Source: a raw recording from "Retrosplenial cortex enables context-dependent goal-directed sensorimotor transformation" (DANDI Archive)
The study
Thirsty head-fixed mice learn to lick for water within 1 s of a 3 ms deflection of one whisker, but only while one of two background noises plays (they alternate every 20 trials); licking after a 10 ms tone is always rewarded. The authors ask how context changes the flow of cortical activity from sensation to movement.

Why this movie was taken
It is one of many recordings, not chosen for what it shows. Awake mouse, left dorsal cortex by widefield fluorescence through the cleared skull; single cells are not resolved. GCaMP6f in layer 2/3 excitatory neurons (line inferred): brighter means more population calcium, but blood volume also alters brightness (no haemodynamic correction). One panel, dF/F minus each pixel's 25th percentile in the clip, -1.2% (black) to +3.8% (white). Anterior right, lateral up, midline along the bottom; the top right corner is outside the brain. 200 frames, 0.15 s each (15 raw frames averaged), 0 to 29.85 s. Brown noise (whisker not rewarded): 2.9 s whisker deflection, first lick ~3.7 s, no water; 13.7 s tone, lick ~14.3 s, water; 22.4 s tone, lick ~23.2 s, water. Other movements are not listed. Approximate atlas positions (x from left, y from top, %): whisker S1 (36,42), whisker S2 (34,26), auditory (26,18), tongue/jaw S1 (61,41), tongue/jaw M1 (74,52), anterolateral motor (80,66), whisker M1/M2 (70,81), retrosplenial (43,90).

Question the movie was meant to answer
Does the signal change around the whisker deflection, tones and licks, and if so where and when?

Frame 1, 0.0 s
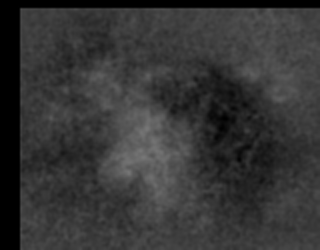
The dorsal cortex of an awake, thirsty mouse is seen here as populations: GCaMP6f in layer 2/3 excitatory neurons brightens when spiking lets calcium in, and each area sums thousands of cells. Normally, a whisker deflection reaches whisker S1 through brainstem and thalamus, then spreads to whisker S2 and whisker motor cortex. A tone enters through auditory cortex, while tongue/jaw and anterolateral motor areas help plan and drive licking, and tongue contact and jaw movement feed back to tongue/jaw S1. The coming stimuli test how far each signal travels along this route: a whisker touch that brown noise marks as unrewarded, then two rewarded tones.

Nothing has been delivered yet, so this pattern is ongoing activity. Tongue/jaw S1 and neighbouring motor cortex sit below their own 25th-percentile level, as expected if the mouse is not licking now. A patch running from the medial part of whisker S1 toward the midline, probably into limb/trunk or parietal cortex, is modestly raised, by roughly 1%. Spontaneous whisking or a posture change could produce that, but no such movement is recorded. Slow blood-volume changes could also contribute, since haemodynamics are uncorrected, so this one frame cannot separate them from calcium.

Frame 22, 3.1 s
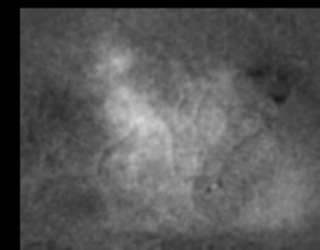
Layer 2/3 populations in the whisker pathway respond to the deflection within about 0.1 s. By 3.0 s two separate foci, at whisker S1 and whisker S2, have each gained about 1.5%, and S1 reaches 2-3% by 3.1 s. They appear in the same frame, so their order is unresolved; in other work S2 spikes lag S1 by only about 2 ms (PMC6004823). A calcium-insensitive GFP mouse in this task shows no such foci after its whisker deflection, which favours calcium.

Medial frontal cortex and the body cortex medial to S1 rise one frame later, at 3.1 s. Spread to whisker motor cortex is expected, but vessels sharpen and the anterior-lateral margin begins to darken in that same frame, so movement has probably started although the first lick is 0.6 s away. This frontal rise therefore cannot be assigned to touch alone.

Tongue/jaw S1 dipped below -1% at 0.6-0.9 s, then stood near 1.4% before the touch. A brief auditory-cortex focus at 1.8 s had no listed sound, and the initial medial patch faded, all signs of ongoing fluctuation.

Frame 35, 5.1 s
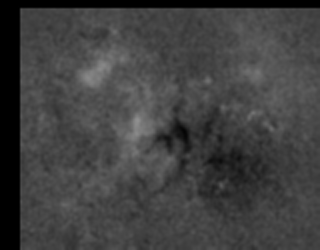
Cortical activity spreads from the whisker pathway into a broad sensorimotor response that is already near its peak before the unrewarded lick, surges again after it, then collapses. At 3.3 s whisker S1 reaches about 3% and tongue/jaw S1 about 2%, and by 3.5 s the maximum lies between them. The first detected lick comes only at 3.7 s, so jaw opening or bracing probably began earlier. After partly fading, whisker, tongue/jaw and body cortex rise together again at 4.2 s, strongest in probable limb/trunk cortex, which suggests a second movement, perhaps another lick.

In a GFP mouse the midline, surface vessels and medial frontal margin also brighten around licks and the anterior-lateral margin darkens, while central cortex does not brighten. The midline, vessel and margin changes at 3.2-4.4 s, and part of the frontal rise, therefore need no firing; the central response is probably calcium.

A focus at the S2-auditory border grows from about 3.8 s and peaks at 4.6 s, outlasting most other activity; self-generated sound or body sensation is possible. By 5.1 s frontal and central cortex fall below baseline along dark, vessel-shaped branches, which the GFP mouse also shows 1-2 s after licking, so blood filling is likely.

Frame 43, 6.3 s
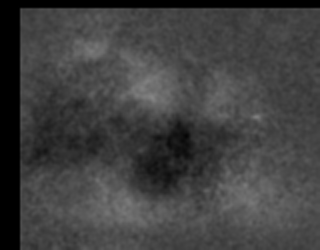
Two processes now seem to overlap: slow blood filling and a fast shift in brightness across cortex. The dark vessel branches between whisker and tongue/jaw S1 widen until, by about 5.7 s, the tissue between them is dark too. This core, reaching medially into probable limb/trunk cortex, largely overlies the territory active around the lick. Its growth about 2 s later fits arteriole dilation and rising blood volume absorbing light, strengthening the earlier haemodynamic reading.

Between 5.8 and 6.0 s, darkening also spreads across whisker S1 and toward posterior, probably visual, cortex, and persists at 6.2 s. At 6.3 s much of it reverses within one frame, and lateral whisker S1, lateral tongue/jaw cortex, medial frontal cortex and a strip near retrosplenial cortex brighten. A shared lull followed by renewed firing is plausible, perhaps with whisking or posture change. Speed alone does not prove it: a GFP mouse in this task shows field-wide steps of up to about 1% in 0.15 s without a calcium sensor, so blood or brain movement remains possible. The S2-auditory focus has faded. No stimulus is listed here, so this is not an evoked response to one.

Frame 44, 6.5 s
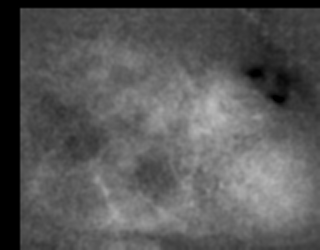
The mouse's layer 2/3 networks have probably entered a new bout of orofacial movement, perhaps an unlisted lick, since no stimulus is given here. Within 0.15 s tongue/jaw S1 rises to about 1.6%, tongue/jaw M1 to 1.4%, and cortex around and medial to the anterolateral motor site to roughly 2%. Whisker S1 brightens only moderately and its lateral focus no longer stands out, so activity now favours the licking circuit over the whisker pathway. Motor and sensory poles rise in the same frame, so command and feedback cannot be ordered.

The sharp anterior-lateral darkening seen around the first lick returns, with a dark strip along the midline. This supports a similar movement, but it also weakens the frontal reading: medial frontal cortex and the midline brighten around licks in a GFP mouse too. The rise over tongue/jaw cortex is not explained that way.

The central dark core shrinks to a medial remnant. New calcium may offset the blood absorption there, and the earlier darkness may have included reduced firing; an optical change with the movement could also contribute.

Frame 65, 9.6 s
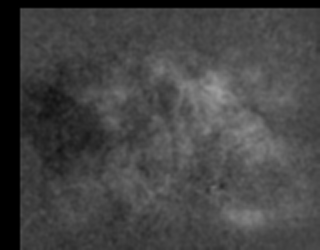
The cortex leaves the orofacial burst and enters spontaneous activity, in which different layer 2/3 populations rise and fall at different times without a listed stimulus. By 6.9 s the frontal and tongue/jaw signals and the anterior-lateral darkening are back near baseline. Fading in under 0.5 s fits GCaMP6f decay after a short movement, so an unlisted lick at 6.5 s remains possible.

The orofacial network then flares without those movement signs: at 7.8-8.0 s a band through tongue/jaw S1 and M1 to the anterolateral motor site climbs to about 2%, and most of it is gone one frame later. This could be a small jaw or facial movement or internally generated activity.

Posterior, probably visual, cortex strengthens from 7.5 s, extends toward auditory cortex by 8.6 s at about 1.5%, and is below baseline at 9.6 s. Cortex between whisker and tongue/jaw S1 darkens by 9.0 s while adjacent probable limb/trunk cortex is raised. From 9.2 s lateral tongue/jaw S1, a strip toward tongue/jaw M1 and then a medial focus near whisker M1/M2 rise. Arousal shifts or whisking could contribute, with blood volume deepening the troughs. The tone is still 4 s away, so these fluctuations set the background for judging its response.

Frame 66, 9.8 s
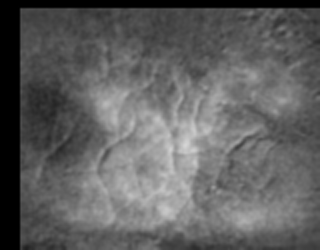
The mouse has probably made an abrupt body movement, perhaps a limb or posture adjustment, that engages layer 2/3 populations across much of sensorimotor cortex. Within 0.15 s, whisker S1 and the probable limb/trunk and parietal cortex medial to it rise from near baseline to about 1.5-2%, with stronger foci at posterior whisker S1, medial to tongue/jaw S1 and near the midline. No stimulus is listed, so self-generated touch, proprioceptive feedback and movement-related arousal are more likely drivers than a sensory cue.

Paired bright and dark edges along the vessels show that the brain itself shifted, which supports movement but makes local amplitudes, especially beside vessels, unreliable. The rise is not uniform: posterior, probably visual, cortex stays low, and the strip toward tongue/jaw M1, already raised at about 1%, gains little. The anterior-lateral margin brightens instead of darkening as it did around the first lick and at 6.5 s, so this looks like a different movement and gives little support for a lick. The medial frontal focus was already present at 9.6 s and roughly doubles; whether it prepared this movement is unknown.

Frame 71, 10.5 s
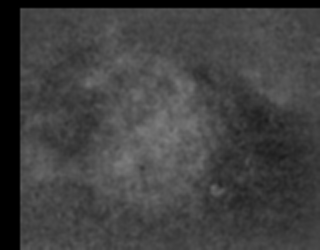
The layer 2/3 response to the probable body movement has become concentrated in body cortex, then largely died away. By 9.9 s the strongest focus lies well medial, in probable hindlimb/trunk S1. At 10.1 s the peak, near 4%, is more anterior and lateral, in probable forelimb S1 beside tongue/jaw S1, with a band still linking the two. This could reflect successive limb movements, their feedback or intracortical spread.

Vessel edges almost vanish by 10.1 s while the signal peaks, so brain displacement cannot explain the main response. Its near-disappearance by 10.5 s fits GCaMP6f decay after a brief firing burst better than blood volume. Whisker S1 participates more weakly, and a faint S2-auditory focus persists.

Frontal and tongue/jaw motor cortex fall slightly below baseline from 10.1 s, again arguing against licking; reduced firing or blood could contribute. No central vessel-shaped darkening has followed yet, but after the first lick it took over a second.

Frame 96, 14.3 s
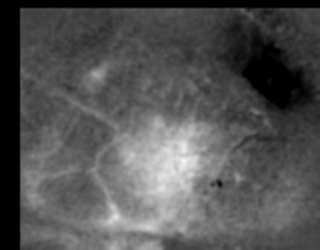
The mouse's layer 2/3 networks turn the tone into a broad body-cortex response that starts before the rewarded lick. Probable limb/trunk cortex, medial to whisker and tongue/jaw S1, climbs from under 1% at the 13.7 s tone to over 2% by 13.9 s and about 3% by 14.1-14.3 s, when the first lick is detected. The anterior-lateral margin starts darkening at 13.9 s, so jaw or body movement probably begins about 0.35 s before tongue contact. Marked tongue/jaw S1 stays low, so reaching or bracing is likelier than tongue feedback. The smooth body-cortex core favours calcium; the bright vessels, midline and weaker medial frontal rise also occur around licks in a GFP mouse.

Auditory cortex reaches about 1% at 13.8-13.9 s and is gone by 14.3 s. The timing suits a sound response, but similar auditory foci arose without tones at 1.8 and 8.7 s. A later S2-auditory border focus resembles the one around the first lick.

Before the tone, central body cortex darkened by 11.1 s, about 1 s after its earlier peak, then recovered by 11.7 s, fitting delayed blood filling, perhaps with reduced firing. Tongue/jaw S1 and neighbouring motor cortex stood near 1.2% at 11.6-12.2 s without a listed lick, so their activation alone cannot identify licking.

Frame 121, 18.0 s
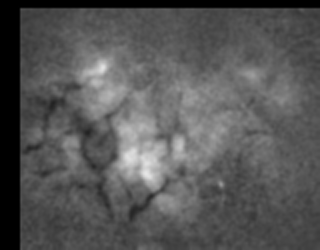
The mouse's body-cortex response ends soon after the rewarded lick, and two new layer 2/3 episodes follow. At 14.8-15.3 s fresh activity appears between whisker and tongue/jaw S1, rising from about 0.5% to 2% as the anterior-lateral darkening lifts. Tongue, jaw or whisker-pad feedback from drinking could drive it.

A larger, longer episode without a listed stimulus begins at 16.0 s, when medial whisker S1, probable limb/trunk cortex and posterior cortex surge, and body cortex exceeds 3.8% by 16.2 s. The margin darkening that accompanied both listed licks is absent, so sustained limb or trunk movement with proprioceptive feedback is likelier than licking. Vessel edges indicate brain shift, but the body-cortex core persists at 17.4-17.7 s as they weaken, favouring calcium.

This core shrinks and fades to patches by 18.0 s, while tongue/jaw S1 is only mildly raised. The S2-auditory focus persists without a tone, so its presence at 14.3 s is weak evidence for sound processing.

The territory active at 15 s is dark by 16.2-16.5 s, over a second later, and posterior cortex darkens at 17.4 s. By 18.0 s posterior tissue partly recovers while vessels stay dark, fitting delayed blood filling, perhaps with reduced firing.

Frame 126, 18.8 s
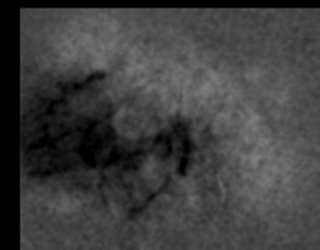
The long sensorimotor episode ends here, after one last brief and widespread rise in layer 2/3 activity. By 18.3 s whisker S2 reaches about 3% and auditory cortex about 2%, and whisker S1, posterior and tongue/jaw cortex have also brightened while the body-cortex core shrinks. No stimulus is listed, so a shared arousal change or more movement is a likelier cause than sound. By 18.6 s the rise has mostly collapsed, which fits GCaMP6f decay once firing falls.

Posterior cortex then darkens well below baseline between 18.6 and 18.8 s, beginning along its dark vessels. The drop is abrupt, nearly 1% in one frame, so a pause in firing may contribute, but a GFP mouse in this task shows equally fast darkening along vessels, and delayed blood filling could account for much of it. The vessel-shaped darkening medial to tongue/jaw S1 deepens over several frames, about 2 s after the body-cortex peak, and also fits blood volume. Lateral and frontal cortex, near the tongue/jaw and anterolateral motor sites, stay mildly raised, so the drop is regional.

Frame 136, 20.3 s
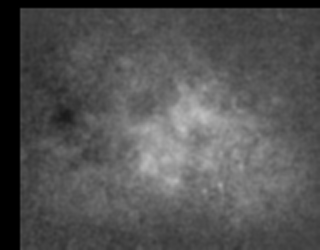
The mouse's layer 2/3 networks pass through a lull and then start another sensorimotor episode, this time beginning in orofacial motor territory. From 18.8 to 19.5 s the mild frontal and lateral activity fades. Posterior, probably visual, cortex sinks into a broad trough below -1.2%, while retrosplenial cortex medial to it stays near baseline. The trough begins along vessels, becomes a uniform core and clears only gradually by 20.3 s, as expected of blood filling, though reduced firing may contribute.

By 19.8 s two foci of about 2% appear, one between tongue/jaw S1 and M1, the other at the anterolateral motor site. Vessel edges are weak, so brain shift explains little. A small jaw or facial movement is plausible, but the anterior-lateral darkening that accompanied both listed licks so far is absent, which argues against a lick like those. The anterolateral focus then fades by 20.3 s as activity shifts back to probable limb/trunk cortex, perhaps through postural feedback. The tone is still 2 s away, so it cannot be the cause.

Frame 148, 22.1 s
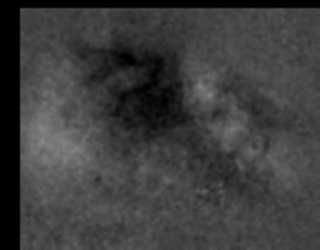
The mouse's layer 2/3 activity runs from a sensorimotor peak into a regional trough, all before the tone at 22.4 s. At 20.6 s activity joins tongue/jaw S1, probable limb/trunk cortex and a strip beside retrosplenial cortex, as expected from a movement with broad feedback. By 20.9 s most of it has collapsed, leaving a focus just posterior to tongue/jaw M1.

Posterior, probably visual, cortex leaves its trough and brightens by 21.1 s, with a separate focus at whisker S2. Arousal or whisking could drive this.

Anterior whisker S1 meanwhile darkens from 21.1 s. The trough covers much of central and frontal cortex by 21.8 s, then concentrates in whisker S1 and S2, reaching about -1.2%, with vessel-like branches. The 1-2 s delay suggests blood filling, though reduced firing may add to it. Tongue/jaw S1 and M1 rebrighten by about 0.5% within 0.3 s while whisker cortex keeps darkening. Because the change is confined to the orofacial strip, resumed firing there is likelier than a general change in blood. Tone and lick responses will therefore start from an uneven baseline.

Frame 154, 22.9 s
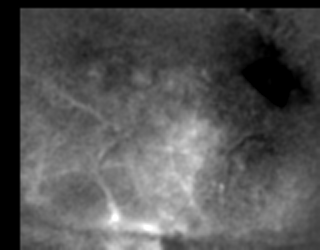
The tone is drawing the thirsty mouse toward licking, and layer 2/3 activity is building mainly in body cortex before the lick at about 23.2 s. Tongue/jaw S1 and M1 activity peaks at 22.2 s and fades by 22.4 s, and the central part of the whisker S1 trough also lifts by then, so both changes began before the tone could act. Its lateral part, toward S2, stays near -0.5% until 22.6 s and lifts only at 22.8 s. A focus beside retrosplenial cortex also precedes the tone.

Faint foci near auditory cortex and lateral whisker S1 appear by 22.6 s but do not last, giving weak evidence for a sound response. A medial focus, probably trunk or parietal cortex, appears then too. By 22.8 s activity fills probable limb/trunk cortex, and it reaches about 2% by 22.9 s, suggesting bracing or early jaw and limb movement ahead of tongue contact.

The anterior-lateral darkening returns from 22.6 s, about 0.5 s before the detected lick, as before both earlier licks, so movement has probably begun. Vessels, the midline and medial frontal cortex brighten with it; a GFP mouse shows this too, so these need not be firing. The low signal around tongue/jaw M1 and the anterolateral motor site is likewise not reliable evidence of motor silence.

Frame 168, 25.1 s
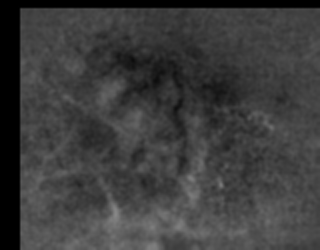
The mouse's lick-associated response is already past its peak when the lick is detected, moves posteriorly and ends in a delayed trough. By 23.3 s, just after the first lick, layer 2/3 activity in probable limb/trunk cortex is fading, while the lateral territory between whisker and tongue/jaw S1 is mildly raised and brightens further by 23.6 s. Tongue and jaw feedback may contribute. The anterior-lateral darkening lasts about 1.5 s, to 24.2 s, against about 1.2 s around the unrewarded lick but only about 0.8 s around the first rewarded one, so its duration does not simply follow reward; no later licks are listed.

By 24.0-24.3 s the remaining core is more posterior, in probable hindlimb/trunk cortex, and a focus appears at the S2-auditory border. That focus arises over 1 s after the tone, too late for a direct sound response; self-generated sound or body sensation is likelier.

From 24.8 s dark, vessel-shaped branches grow across whisker S2, lateral whisker S1 and the border of tongue/jaw S1. Appearing 1.5-2 s after the activity, they fit delayed blood filling, as in a GFP mouse after licking, while patches of whisker S1 stay near baseline.

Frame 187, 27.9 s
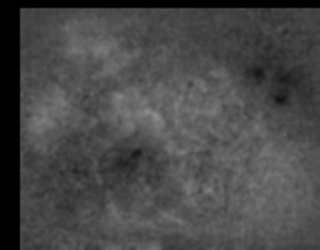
The mouse's layer 2/3 networks run through another probable movement episode and its aftermath, with no listed stimulus. At 25.5 s probable limb/trunk cortex surges to about 2.5%, while the lateral trough persists. The anterior-lateral darkening seen around the licks is absent, so a limb or trunk movement is likelier than a lick. By 25.9 s the surge has largely collapsed, leaving a rounded focus over whisker S1, perhaps from whisking or self-touch that outlasted it.

Darkening then revisits these territories: probable limb/trunk cortex by 26.4 s and whisker S1 by 27.0 s, each about 1 s after its activity. That matching place and delay fit blood filling, perhaps with reduced firing. The medial core deepens and shifts posteriorly before weakening by 27.9 s, as whisker S1 and the tissue toward tongue/jaw S1 recover.

A focus in auditory cortex grows from 26.6 s to about 1.5% at 27.2 s and reaches S2 by 27.4 s, 4-5 s after the tone, so it is not a direct tone response; arousal or self-generated sound is possible. By 27.9 s discrete dark spots appear at the same anterior-lateral margin that darkened around the licks, which suggests a similar movement beginning rather than motor silencing.

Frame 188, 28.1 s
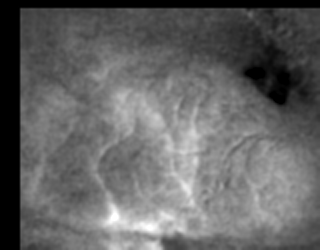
The mouse has probably begun another abrupt movement, perhaps an unlisted lick, with no listed stimulus. Within 0.15 s, layer 2/3 signal rises over whisker S1, the territory toward tongue/jaw S1 and probable forelimb cortex to roughly 1.5-2%.

The strongest brightening, however, follows branching surface vessels and the midline beside retrosplenial cortex. Vessels contain no GCaMP, and a GFP mouse shows the same lines, midline and medial frontal brightening around licks, so brain displacement or altered blood absorption explains them better than firing; neither retrosplenial nor medial frontal activation can be inferred. The anterior-lateral spots seen at 27.9 s deepen and gain a sharp border. This margin darkened around all three listed licks and at 6.5 s, but not in the body-movement episodes at 9.8, 16.2 or 25.5 s, which favours an orofacial movement without proving a lick, and gives no evidence of motor silencing.

The medial trough in probable limb/trunk cortex lifts to near or above baseline but stays dimmer than its surroundings; new calcium, brain shift or blood could each offset it. The S2-auditory border brightens with the rest while auditory cortex itself stays flat, so the rise is not uniform.

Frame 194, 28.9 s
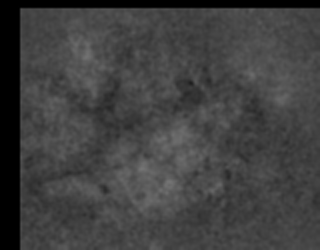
The probable movement at 28.1 s leaves a brief layer 2/3 response that narrows onto body cortex and then dies away. At 28.2 s activity is broad, strongest between whisker and tongue/jaw S1; by 28.4 s the peak lies more medially, in probable forelimb S1, where it sharpens to about 3% at 28.7 s. Bright vessels and the anterior-lateral spots have largely gone by 28.5 s, so brain shift cannot explain this later peak, which fits limb or postural feedback. Medial frontal cortex has also faded, giving no support for sustained licking.

At 28.8 s the focus loosens and extends posteriorly into probable hindlimb/trunk cortex, filling the earlier trough, then falls below 1% by 28.9 s, as expected of GCaMP6f once firing stops. Meanwhile the S2-auditory signal moves into auditory cortex, over 6 s after the tone; self-generated sound or arousal is likelier. Patches near whisker S2 and lateral tongue/jaw S1 darken, possibly as blood filling begins.

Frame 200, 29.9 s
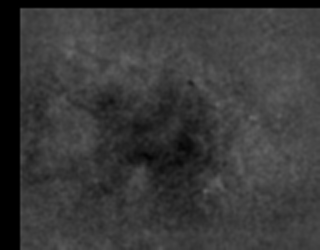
The cortex has left the last probable movement and is in its aftermath, with layer 2/3 calcium gone and blood probably filling the tissue that was active. Body-cortex signal is nearly gone by 29.1 s as whisker S1 darkens. By 29.4 s the trough also covers probable forelimb S1 and the tissue toward tongue/jaw S1, where its core reaches about -1.2%. Whisker S1 was active before forelimb S1 peaked, and the two darken in that order, each roughly 0.7-1 s later, which fits delayed blood filling.

A patch between whisker and tongue/jaw S1 lightens by 29.6 s and dims again by 29.9 s, so firing may fluctuate too, though small rapid steps also occur without calcium in a GFP mouse. The auditory focus fades, while frontal cortex stays near baseline.

Over the clip, the paired whisker S1-S2 response is the clearest sensory event. Tone responses remain uncertain. Body-cortex surges occur both around licks and in unlisted episodes, so they cannot identify licking. The anterior-lateral darkening separates them better: it begins 0.35-0.55 s before all three listed licks and otherwise appears mainly at 6.5 and 28.1 s, which makes those two episodes the likeliest unlisted orofacial movements.

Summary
In mouse dorsal cortex, layer 2/3 populations carry touch, sound and movement signals as calcium rises summed over thousands of cells, and active tissue also draws in light-absorbing blood. After the whisker deflection at 2.9 s, whisker S1 and S2 rose together by 3.0 s, and medial frontal and body cortex followed at 3.1 s, when movement signs began. The response peaked between whisker and tongue/jaw S1 and in probable limb/trunk cortex around the unrewarded lick (3.3-4.2 s) and had collapsed by about 5 s. Before and around the rewarded licks (13.9-14.3 and 22.8-23.3 s), body cortex dominated. Similar or larger episodes without listed events arose at 9.8-10.1, 16.0-17.7, 20.6, 25.5 and 28.1-28.8 s, probably from limb, postural or orofacial movement. Many were followed 0.7-2 s later by darkening over the same territory, as at 29.4 s, which fits blood filling, perhaps with reduced firing. Between episodes, regional activity kept fluctuating, as when tongue/jaw S1 and M1 flared briefly to about 2% at 8.0 s.

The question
Partly. The whisker response is clearest: within about 0.1 s, whisker S1 and S2 each gained about 1.5% as separate foci, and S1 reached 2-3% by 3.1 s. A calcium-insensitive GFP mouse shows no such foci. Their order is unresolved, and this is one trial, so the effect of context cannot be judged. Tone responses are uncertain: auditory cortex reached about 1% just after the 13.7 s tone and only about 0.3% after the 22.4 s tone, while larger rises came without tones (2% at 18.3 s). Signal changed before and around all three licks, mainly between whisker and tongue/jaw S1 or in probable limb/trunk cortex, starting 0.4 s or more before lick detection. The central rises are probably calcium, because central cortex does not brighten around licks in the GFP mouse; the midline, vessel and medial frontal rises do occur there and cannot be counted as activity. Similar unlisted episodes (16.8, 28.7 s) prevent attributing the central rises specifically to licking.

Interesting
1. A sharp darkening at the anterior-lateral margin, at or beyond the edge of the brain, begins 0.35-0.55 s before each listed lick and otherwise appears mainly at 6.5 and 28.1 s; it is absent from the large episodes at 9.8, 16.2 and 25.5 s. It also occurs around licks in the GFP mouse, so it is not neural, but it may mark the start of jaw movement and separate lick-like from body movements. Confidence is moderate, from three licks. Jaw video aligned to the margin signal would test it.

2. Probable limb/trunk cortex often outweighs tongue/jaw cortex around rewarded licks; marked tongue/jaw S1 was low at 14.3 s. Bracing or reaching may be part of licking. Confidence is moderate, because brain shift alters the signal and limb/trunk borders are inferred. Limb video, a lick sensor and regression across many trials could separate them.

3. Darkening sometimes retraces earlier activity: at 29.1-29.9 s, whisker S1 then probable forelimb S1 darken in the order they were active, and the cortex active at 15 s is dark by 16.5 s. This suggests local neurovascular coupling, with moderate confidence. Abrupt steps are not proof of firing, since the GFP mouse changes by up to about 1% in 0.15 s. Reflectance imaging or isosbestic excitation in the same mouse would separate blood from calcium.

